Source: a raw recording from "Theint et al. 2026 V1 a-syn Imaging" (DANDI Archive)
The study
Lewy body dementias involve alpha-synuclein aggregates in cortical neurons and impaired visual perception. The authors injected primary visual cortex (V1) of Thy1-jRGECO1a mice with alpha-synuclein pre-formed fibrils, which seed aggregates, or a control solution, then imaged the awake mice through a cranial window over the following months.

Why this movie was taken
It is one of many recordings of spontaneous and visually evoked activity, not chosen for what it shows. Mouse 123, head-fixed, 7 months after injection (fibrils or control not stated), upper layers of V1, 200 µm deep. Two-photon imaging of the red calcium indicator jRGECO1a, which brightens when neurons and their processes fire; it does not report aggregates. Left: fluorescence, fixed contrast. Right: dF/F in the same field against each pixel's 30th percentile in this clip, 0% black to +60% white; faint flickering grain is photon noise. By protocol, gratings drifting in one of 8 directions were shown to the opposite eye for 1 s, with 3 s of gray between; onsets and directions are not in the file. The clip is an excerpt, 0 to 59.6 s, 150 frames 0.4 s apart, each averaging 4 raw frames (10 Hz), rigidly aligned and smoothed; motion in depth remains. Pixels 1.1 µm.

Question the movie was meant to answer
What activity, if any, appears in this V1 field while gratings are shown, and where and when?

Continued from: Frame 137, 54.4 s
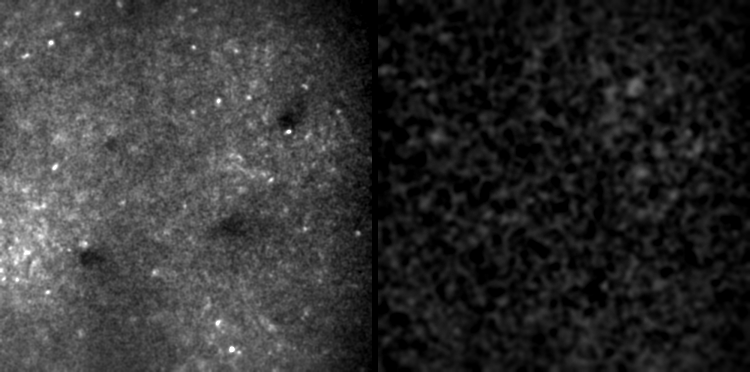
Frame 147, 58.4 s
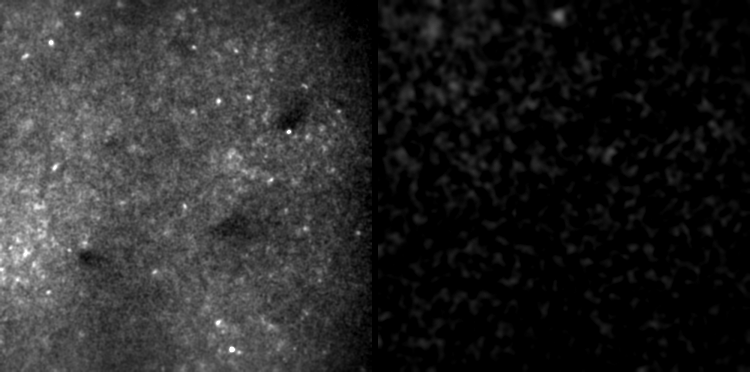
One neuron beside the upper vessel gives the strongest compact signals of the clip so far, from two separate bursts of spikes. It brightens by about 38% at 55.2 s, is barely detectable at 55.6 and 56.0 s, returns at the same site at 56.4 s, peaks at about 44% at 56.8 s and is faint by 57.2 s. A matching soma-sized body stands out in raw fluorescence. With an indicator that loses half its signal in under 0.2 s in these mice (PMC6181368), falls this quick are expected, and the cell stays dark at 56.0 s while the field around it is bright, so an interruption by defocus is unlikely. It is at the same site as the cell that fired at 4.4, 26.8 and 30.4 s.

The neuropil rise of 54.4 s has largely gone by 54.8 s, so it was not sustained recruitment. Shared signal rises again at 56.0 s and declines slowly. By 58.4 s about half of the field is at or below baseline, with weak signal left toward the upper-left; a new compact spot at the upper edge may be another neuron. The cell's episodes keep no fixed 4 s timing, which suits spontaneous firing or a preference for only some gratings, so its visual drive remains unproven.

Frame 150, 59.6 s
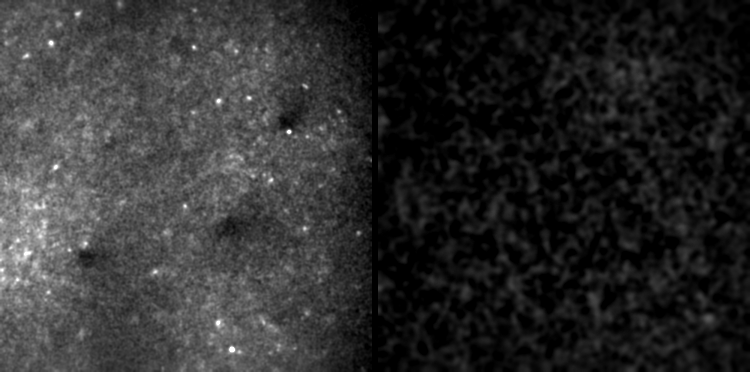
Upper-layer V1 ends the clip by rising out of a trough, with no neuron clearly firing. The candidate at the upper edge halves at the same site by 58.8 s and is gone by 59.2 s, which fits a short burst followed by calcium clearance. The weak upper-left signal also fades.

Between 59.2 and 59.6 s, shared neuropil signal returns in one step, stronger around the upper vessel. Common input to axons and dendrites could do this, and fine tissue structure hardly changes, so depth movement is not the obvious cause.

Across the minute, the best-supported activity is sparse, brief firing in individual cells, repeatedly near the upper vessel and between it and the central vessel. The pair of sites between the vessels stands out: its clear episodes start at 6.4, 10.4 and 30.4 s, and its weaker ones near 18.8, 23.2, 42.4, 46.8 and 50.8 s, all within 0.8 s of the same point in a 4 s cycle. That is suggestive of grating-driven firing. Other cells, including the one beside the upper vessel, keep no such timing. Without stimulus times the drive cannot be proved, and nothing here shows a deficit.

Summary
Upper-layer V1 at this depth is a felt of axons and dendrites around scattered, mainly pyramidal, labelled neurons. Spiking admits calcium, which brightens jRGECO1a quickly; in V1 of Thy1-jRGECO1a mice the signal then halves within about 110 to 180 ms (PMC6181368), so bursts can come and go within a frame or two. Over this minute firing was sparse and brief. The best candidates are a neighbouring pair between the upper and central vessels (6.4 to 7.2, 10.4, 30.4 to 30.8 s), a cell beside the upper vessel (4.4, 26.8, 30.4 to 30.8, 55.2, 56.4 to 56.8 s), three other cells at 6.8, 7.2 and 7.6 s, one near the upper edge from 15.2 to 16.0 s, and weaker staggered cells at 44.0 to 44.4 and 48.0 to 50.0 s.

Neuropil rises of a few percent spread over most of the field, for example at 4.4, 6.0 to 7.2, 10.4, 15.2, 26.8 and 54.4 s, with troughs at 14.0, 34.0, 38.4, 46.4 and 51.2 s. Their speed is compatible with calcium. The contrast of the vessel gaps does not follow them, and the steady points on average do not either. Fine structure shifts at some (15.2, 38.4, 48.0, 51.2 s) but hardly at others (4.4, 14.0, 54.4, 59.6 s), so depth movement may add to some of the swings without explaining them all.

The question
The movie answers this in part. Activity occurs in isolated, soma-sized sites, mainly near the upper vessel and between it and the central vessel, best seen at 6.4 to 7.6, 10.4, 26.8, 30.4 and 55.2 to 56.8 s.

There is also a sign of the stimulus cycle. The pair between the vessels lights in eight episodes, three strong and five weak, all within 0.8 s of the same point in a 4.0 s cycle, unlikely by chance (p about 0.0001, or 0.007 for the three strong ones). Differences in brightness across the field carry a weak rhythm of about 1%, strongest at exactly 4.0 s. Two other grating recordings of this dataset, one of them in this mouse, are also strongest at 4.0 s; two spontaneous ones are not. Grating drive of a few cells and some neuropil is therefore likely, but onsets and directions are missing, so tuning, latency and proof are out of reach. The weak neuropil rhythm could include stimulus-linked blood-volume changes. Nothing shows a deficit, and nothing here speaks to alpha-synuclein, since treatment is unstated.

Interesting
1. Two cells about 13 µm apart keep the timing of the stimulus cycle, while the cell beside the upper vessel, which fires as strongly, does not. The pair may prefer some of the gratings and the other cell may follow arousal. Confidence in the 4 s timing is moderate, because the weak episodes are near the noise. The full recording with stimulus times and directions would decide.

2. Shared neuropil swings are large beside the 4 s rhythm and mostly reverse within a second. They could be arousal-linked volleys, movement in depth, or both; the slow change in fine structure over the minute suggests some focus drift. Confidence in any one cause is low. A calcium-insensitive second fluorophore, fast z-stacks and running or pupil tracking would separate these.

3. Small bright points persist throughout, mostly without calcium-like transients. Non-responsive jRGECO1a accumulates in lysosomes in mouse V1 (PMC4846379), which fits, but lipofuscin would look similar, and their number might reflect age or cell stress. Confidence in either identity is low. Emission spectra, unlabelled littermates and post-mortem LAMP1 and phospho-synuclein staining would test this.

